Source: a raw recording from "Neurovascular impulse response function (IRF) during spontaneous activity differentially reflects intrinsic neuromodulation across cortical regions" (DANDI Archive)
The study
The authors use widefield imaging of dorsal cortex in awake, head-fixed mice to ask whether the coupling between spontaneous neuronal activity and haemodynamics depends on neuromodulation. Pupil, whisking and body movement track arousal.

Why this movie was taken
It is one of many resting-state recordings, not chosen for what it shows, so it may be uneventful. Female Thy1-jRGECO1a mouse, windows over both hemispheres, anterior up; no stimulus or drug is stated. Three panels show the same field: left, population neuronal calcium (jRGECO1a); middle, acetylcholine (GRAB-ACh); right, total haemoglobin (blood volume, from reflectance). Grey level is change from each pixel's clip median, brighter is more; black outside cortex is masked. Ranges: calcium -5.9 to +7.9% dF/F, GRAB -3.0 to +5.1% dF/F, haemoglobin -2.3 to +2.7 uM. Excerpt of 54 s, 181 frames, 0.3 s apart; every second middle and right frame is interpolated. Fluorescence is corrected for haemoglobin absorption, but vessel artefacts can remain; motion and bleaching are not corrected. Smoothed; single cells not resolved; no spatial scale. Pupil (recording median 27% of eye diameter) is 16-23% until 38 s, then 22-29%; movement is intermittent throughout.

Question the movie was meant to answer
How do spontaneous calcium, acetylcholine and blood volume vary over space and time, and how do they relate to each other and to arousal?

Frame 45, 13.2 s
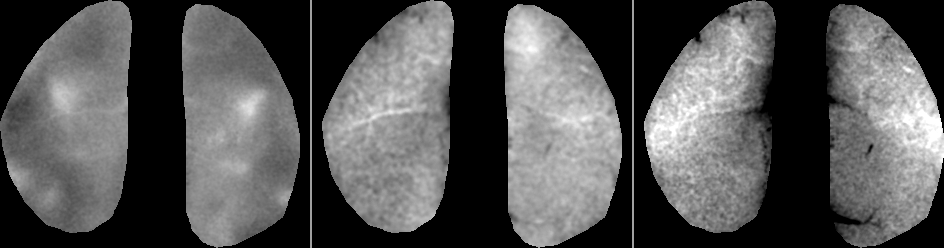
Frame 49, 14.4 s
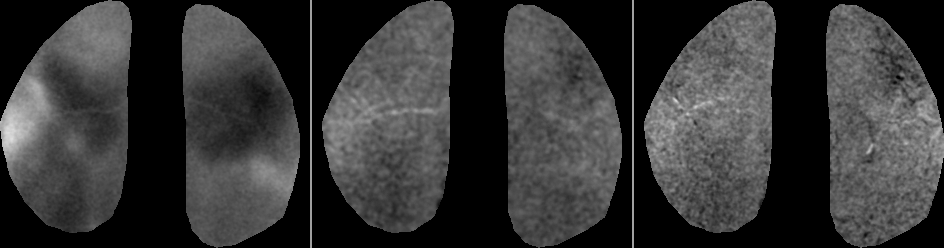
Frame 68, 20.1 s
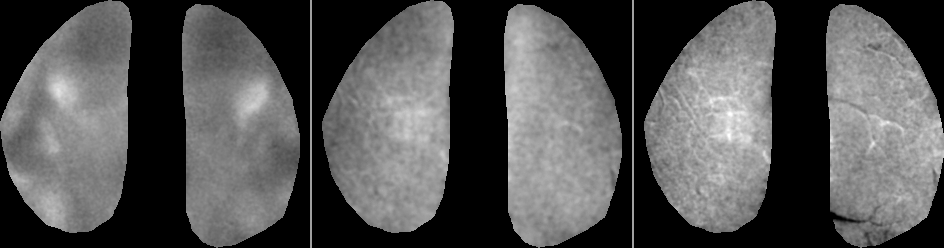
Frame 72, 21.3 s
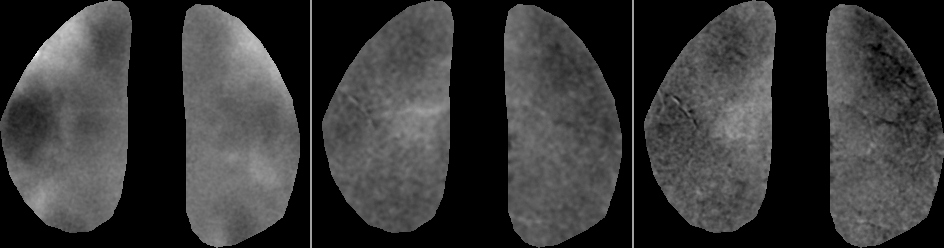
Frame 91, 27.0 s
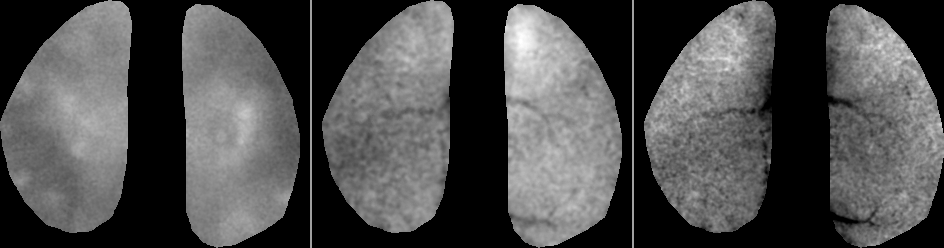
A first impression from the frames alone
Regional silence follows most acetylcholine pulses by about 1 to 2 s. Seen: acetylcholine highs near 3.0, 13.2, 27.0, 33.6, 38.4-39.0 and 48.0 s are followed by sensorimotor silences near 5.1, 14.4, 28.2, 34.8, 40.5 and 49.8 s. At 13-14 s and 27-28 s the order is the same: vein emptying with acetylcholine, a posterior dip, then sensorimotor shutdown. Established: acetylcholine usually suppresses down states, so silence timed to its fall is notable. Inference: withdrawal of cholinergic tone, the end of movement, or fatigue after the accompanying burst could time the silence. Silences at 7.8, 26.1 and 30.9 s lack a clear preceding pulse, so it is not a necessary trigger.

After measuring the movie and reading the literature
Brief cortical quiet often follows acetylcholine pulses
In 27 of 40 acetylcholine pulses from five clips of three mice, sensorimotor cortex dipped in activity 1-2 seconds later, above the 43% expected by chance but strongly in only one clip, and because bursts of nerve-cell activity usually accompany the pulses, it is untested whether acetylcholine causes the quiet.

What cannot be settled comes first. The movie gives movement only as 2 s means and has no ACh release without movement, so the cause of the silence is untested. The source paper was not accessible.

What is seen: brief acetylcholine (ACh) rises over the cortex usually arrive with a calcium burst. One to two seconds later, patches of sensorimotor cortex, often on both sides, fall below their usual level. In this clip that followed 9 of 10 ACh peaks, against 0.43 by chance (p=0.006; median p=0.031 over settings). The idea came from the same clip, so the held-out clips matter more: 18 of 30 in four other ACh clips (p=0.03), but 11 of 19 and not significant in the two other mice. No other clip is significant alone, and one runs the other way. All five clips give 27 of 40. The norepinephrine clip does not show it. The claim covers five clips from three mice, no wider. Posterior-first order was not confirmed.

What times the silence? In the main clip, calcium bursts (8/9 and 7/8) and midline-vein darkening (10/12) predict it about as well as ACh (9/10). Movement goes with calcium in the same 2 s and with lower calcium in the next. This favours an event that drives both signals, then an undershoot. But several results go against that reading. The movement lag does not repeat elsewhere. In held-out clips ACh is a better trigger than calcium or veins, and 8 of 9 ACh peaks without a calcium burst were followed by silence, against 10 of 21 with one. Against an ACh cause, burst-adjusted correlations have no consistent sign, high-ACh bursts in other mice were not followed by more silence (6/13 against 11/16), and ACh adds nothing to calcium history, in a test of limited power.

Processing could contribute. Removing local haemoglobin reduces 9/10 to 7/10 (p=0.049), and haemoglobin is low at silences, so over-correction is not excluded. Crosstalk could inflate the coincidence. Clip-median subtraction makes 'silence' relative.

The nearest opened papers show joint calcium/ACh recording and cholinergic axons tracking small movements. What is left as new is a modest post-ACh calcium dip. All full runs at 10 Hz, matched for burst and movement offset, would decide it.

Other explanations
1) ACh itself, or its withdrawal, times the silence: about 20%. For: the held-out results above (18/30; 8/9 without a calcium burst); same-mouse pooled sensorimotor bursts followed by silence in 14/17 with high ACh and 5/10 with low ACh (Fisher p=0.10). Against: in the other ACh mice 6/13 with high and 11/16 with low ACh; burst-adjusted partial correlation of ACh with the next minimum is +0.31 in the main clip and -0.17 to +0.37 elsewhere, where negative would support it; no regression gain in any clip (p=0.10-0.80 in ACh clips). ACh peaks without bursts may simply lie in low-calcium periods; not tested. 
2) Frequent slow calcium fluctuations plus chance and selection: about 20%. For: baseline 0.43, in-sample choice, no other clip significant alone, one clip reversed. Against: 27 of 40 pooled, 18 of 30 held out. 
3) Optics or processing: about 10%. For: ACh tracks vein darkening in all five ACh clips (midline index r=-0.62 to -0.75); the methods paper discusses jRGECO1a crosstalk into green; local haemoglobin is low at silences (-0.54 uM in the main clip), as over-correction would give, and removing it weakens the effect to 7/10. Against: low haemoglobin is also what reduced activity could give; dips are not vascular in shape; under-correction would give the opposite sign. Any filtering by the authors that makes an undershoot was not checkable.

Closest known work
Nearest opened: PMC11177117 (passages): same two indicators recorded together in awake mice; it does not test, in the passages read, what follows an ACh peak. 
PMC10238096 (opened in passages): cholinergic axons track twitches, whisking and walking across dorsal cortex; explains pulses with movement, no calcium silence afterwards in the passages read. 
PMC10592480 (opened in passages): cortical activity and fluctuations around locomotion onset and offset; no ACh. 
PMC11136495 (opened in passages): nothing on this in the passages returned. 
PMC9876570 (abstract only): awake post-ripple deactivation, a possible different trigger. 
Lohani et al. 2022 (cited in PMC10238096) was searched for and not found, so not read. 
Left as new: only the 1-2 s calcium dip locked to ACh peaks, 27 of 40, cause untested.

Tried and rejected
ACh added to calcium history: no gain, low power. Burst matching: only 2 low-ACh sensorimotor bursts in the main clip. Posterior lead: no consistent order. Vein darkening as a general trigger: fails in held-out clips, 19/44. Movement-offset triggering: not possible with 2 s means. Clipping (0.2% of calcium pixels each end) and duplicate frames: not a cause. Subtracting each pixel's clip median is a constant and cannot make a timed dip, but it means 'silence' is relative to this clip, not an absolute stop of firing. Calcium is sampled every 0.3 s and ACh every 0.6 s, so lags are only good to about 0.6 s; interpolated ACh frames were not used for peaks.

